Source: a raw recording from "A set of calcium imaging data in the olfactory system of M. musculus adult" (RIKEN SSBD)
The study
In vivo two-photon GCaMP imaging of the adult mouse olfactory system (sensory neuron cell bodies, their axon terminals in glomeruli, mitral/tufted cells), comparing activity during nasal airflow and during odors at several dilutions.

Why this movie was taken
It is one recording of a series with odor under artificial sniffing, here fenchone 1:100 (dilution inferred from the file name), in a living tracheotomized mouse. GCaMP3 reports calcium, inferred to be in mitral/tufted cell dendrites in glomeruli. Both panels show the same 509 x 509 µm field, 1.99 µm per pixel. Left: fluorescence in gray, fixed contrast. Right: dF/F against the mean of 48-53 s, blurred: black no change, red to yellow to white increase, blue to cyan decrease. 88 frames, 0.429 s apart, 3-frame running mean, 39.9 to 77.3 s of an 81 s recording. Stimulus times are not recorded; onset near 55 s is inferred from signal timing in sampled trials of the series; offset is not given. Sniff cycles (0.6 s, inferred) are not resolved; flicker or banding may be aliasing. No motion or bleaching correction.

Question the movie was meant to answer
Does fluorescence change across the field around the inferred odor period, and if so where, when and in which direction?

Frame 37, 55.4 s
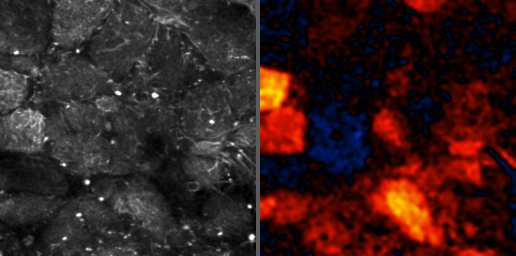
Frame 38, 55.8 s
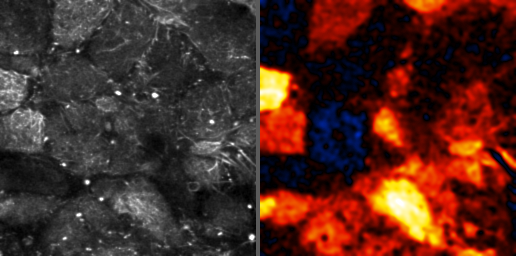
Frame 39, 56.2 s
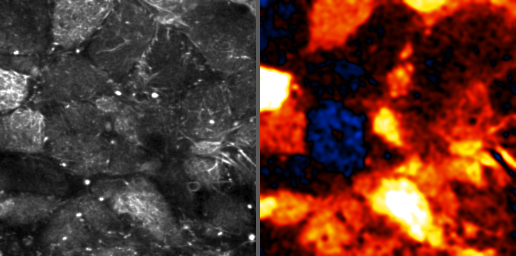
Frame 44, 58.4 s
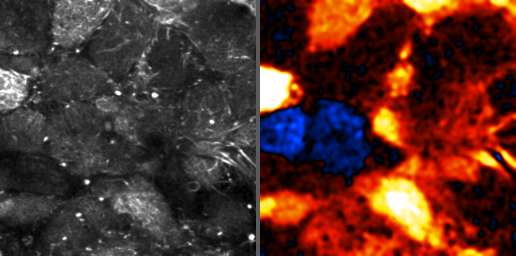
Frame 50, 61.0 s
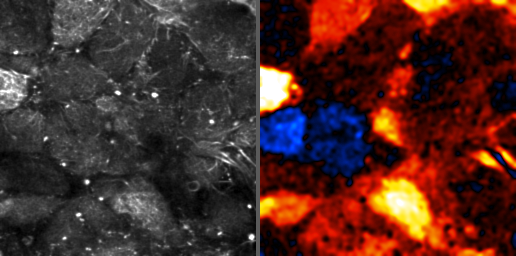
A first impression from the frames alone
Fast excitation-to-suppression reversal inside one glomerulus that outlasts the odor. Seen: it rises to about 30% by 55.4-56.2 s, is below baseline by 57.1 s, fills to its border by 58.4 s, and stays low for almost 20 s with only partial recovery. Its adjoining edge glomerulus is at the display ceiling meanwhile. Established: GCaMP3 decay and receptor adaptation readily explain lost excitation, but not a long undershoot. Inference: late-recruited inhibition, or odor antagonism of airflow-driven receptors, removes ongoing activity. The high resting brightness of this glomerulus would allow a large fall.

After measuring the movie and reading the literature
One glomerulus fires briefly, then falls silent
In a mouse smelling fenchone, one unit of the brain's smell map lit up for about a second, then went dimmer and steadier than at rest for the remaining 10 seconds or so of odor and several seconds after it, in all three repeats.

What causes this reversal cannot be tested here: no recording of sensory axons, of airflow alone, or with inhibition blocked was available. What follows concerns one glomerulus, in one animal, in 3 of 3 trials.

Mitral and tufted cells, the bulb's output neurons, are active even without odor, partly because nasal airflow drives the nose. A glomerulus with high resting calcium can therefore lose signal as well as gain it. This one does both.

The first reader's description holds. The glomerulus rises at 55.4 s, peaks at +44 % and is below rest by 57.1 s. It then sits near -27 % until about 69 s and is at -15 % at 77 s. The movie is a three-frame average; undoing that approximately leaves an excitation of one or two raw frames, roughly one or two inferred sniffs, somewhat longer in one repeat. The reversal fills one compact outline and is essentially absent elsewhere in the field. Averaging cannot create a plateau below rest; drift is small and the region never clips.

Two measurements describe the dim phase. Resting brightness differs between trials (55, 50, 60), yet the floor barely does: 40.1, 41.4, 40.0. Second, the glomerulus's flicker falls five- to sevenfold, to about pixel noise. Of 225 overlapping blocks covering the field, only one, inside this glomerulus, loses over 70 % of its flicker in all three trials. Together they make near-complete loss of ongoing calcium activity the best reading, though no spikes were recorded.

Some results count against making more of it. Two other glomeruli also reach closely repeated low levels, so a common floor is not unique. An unresponsive area quiets about twofold. With one dilution, all-or-none shut-off cannot be told from graded suppression.

The quiet outlasts the odor. Other glomeruli drop at 67.4-67.8 s, the inferred offset; this one recovers only from 72.1-74.7 s.

Late-recruited inhibition in the bulb fits. So does lost sensory drive; the reader's argument that adaptation cannot give an undershoot is too strong if resting activity is itself sensory-driven (inference). The nearest paper opened, PMC8059884, points both ways: its abstract says suppression nearly always came with reduced glutamate, but under anesthesia suppression was commoner in calcium than in glutamate. I keep the two about equal.

Excited-then-suppressed glomeruli are known (3.5 % of glutamate responses), as are airflow-dependent basal maps. The likely source paper could not be opened and may plot this field. What remains is a clean, repeatable case of a known kind with an unusually quiet floor.

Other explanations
1. Inhibition within the bulb, recruited over 1-2 s. For: strongly driven neighbours; calcium suppression commoner than glutamate suppression under anesthesia. Against: no direct evidence here; adjacent 'Big' falls from onset without a rise, so no single shared delay. About 45 %.
2. Lost sensory drive (adaptation, block or antagonism at the receptor). For: lasts 4-7 s past odor; abstract of PMC8059884. Against: no sensory-axon movie. About 45 %.
3. Focus, motion or intrinsic optical change. Against: small drift, strict border, unchanged neighbours, unique fluctuation loss. About 3 %.
4. Bleed-through or neuropil making the early rise. Against: bottom quadrants rise as much as top ones; rise ends while the edge glomerulus still climbs. About 4 %.
5. High spontaneous state in the chosen baseline. Changes the percentage, not the reversal or the floor. About 3 %.
These concern the cause; 1 and 2 both contain the loss of ongoing activity.

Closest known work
Nearest: PMC8059884 (opened; eNeuro 2021): glutamate and calcium in mouse mitral/tufted glomeruli. Biphasic glutamate responses in 3.5 % (26/748) of pairs; suppressive components in 17 % of significant calcium and 7 % of glutamate responses under anesthesia. Same: excitation then suppression, glomerular scale, same cells. Differs: 2-4 s odors, other indicators. Left as new: in one glomerulus, the repeatable floor with loss of fluctuation, lasting past a roughly 12 s odor; not seen in the passages read.
PMC11908152 (opened): suppressed and non-monotonic mitral/tufted glomeruli; concentration, not within-odor reversal, in passages read.
PMC13116878 (opened): glomerulus-specific basal activity, partly airflow-driven; supports a resting signal that can be lost.
PMC4219419 (opened): mitral cells show slow temporal modulation; cell bodies rather than glomeruli.
PMC7335155 (opened): antagonism in sensory neurons with mixtures.
PMC4585128 (opened): prolonged-odor habituation from reduced peripheral input; search terms for undershoot found no match.

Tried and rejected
- Motion, splicing, clipping: rejected.
- Averaging or projection: the 3-frame mean lowers and widens the rise and smooths noise equally before and during odor, so it cannot make a plateau below rest or a selective loss of fluctuation. Fixed-contrast 8-bit gray and gamma were inverted, and scale agrees between files. The black level is unknown, so percentages are approximate. The excerpt ends at 77.3 s, so full recovery is not seen. One plane only.
- Bright-fibre-only effect: rejected.
- Reversal elsewhere: only specks up to 79 px near moving fibres at lower right.
- General quieting by odor: median block ratio 1.4, i.e. more fluctuation; but a MidLeft block also falls below 0.5 in 3 of 3 trials (0.44, 0.49, 0.40), and it is unresponsive. 'Big' falls only slightly.
- Common floor as a unique property: not upheld (Big and Top).
- Deconvolution is regularised and approximate.

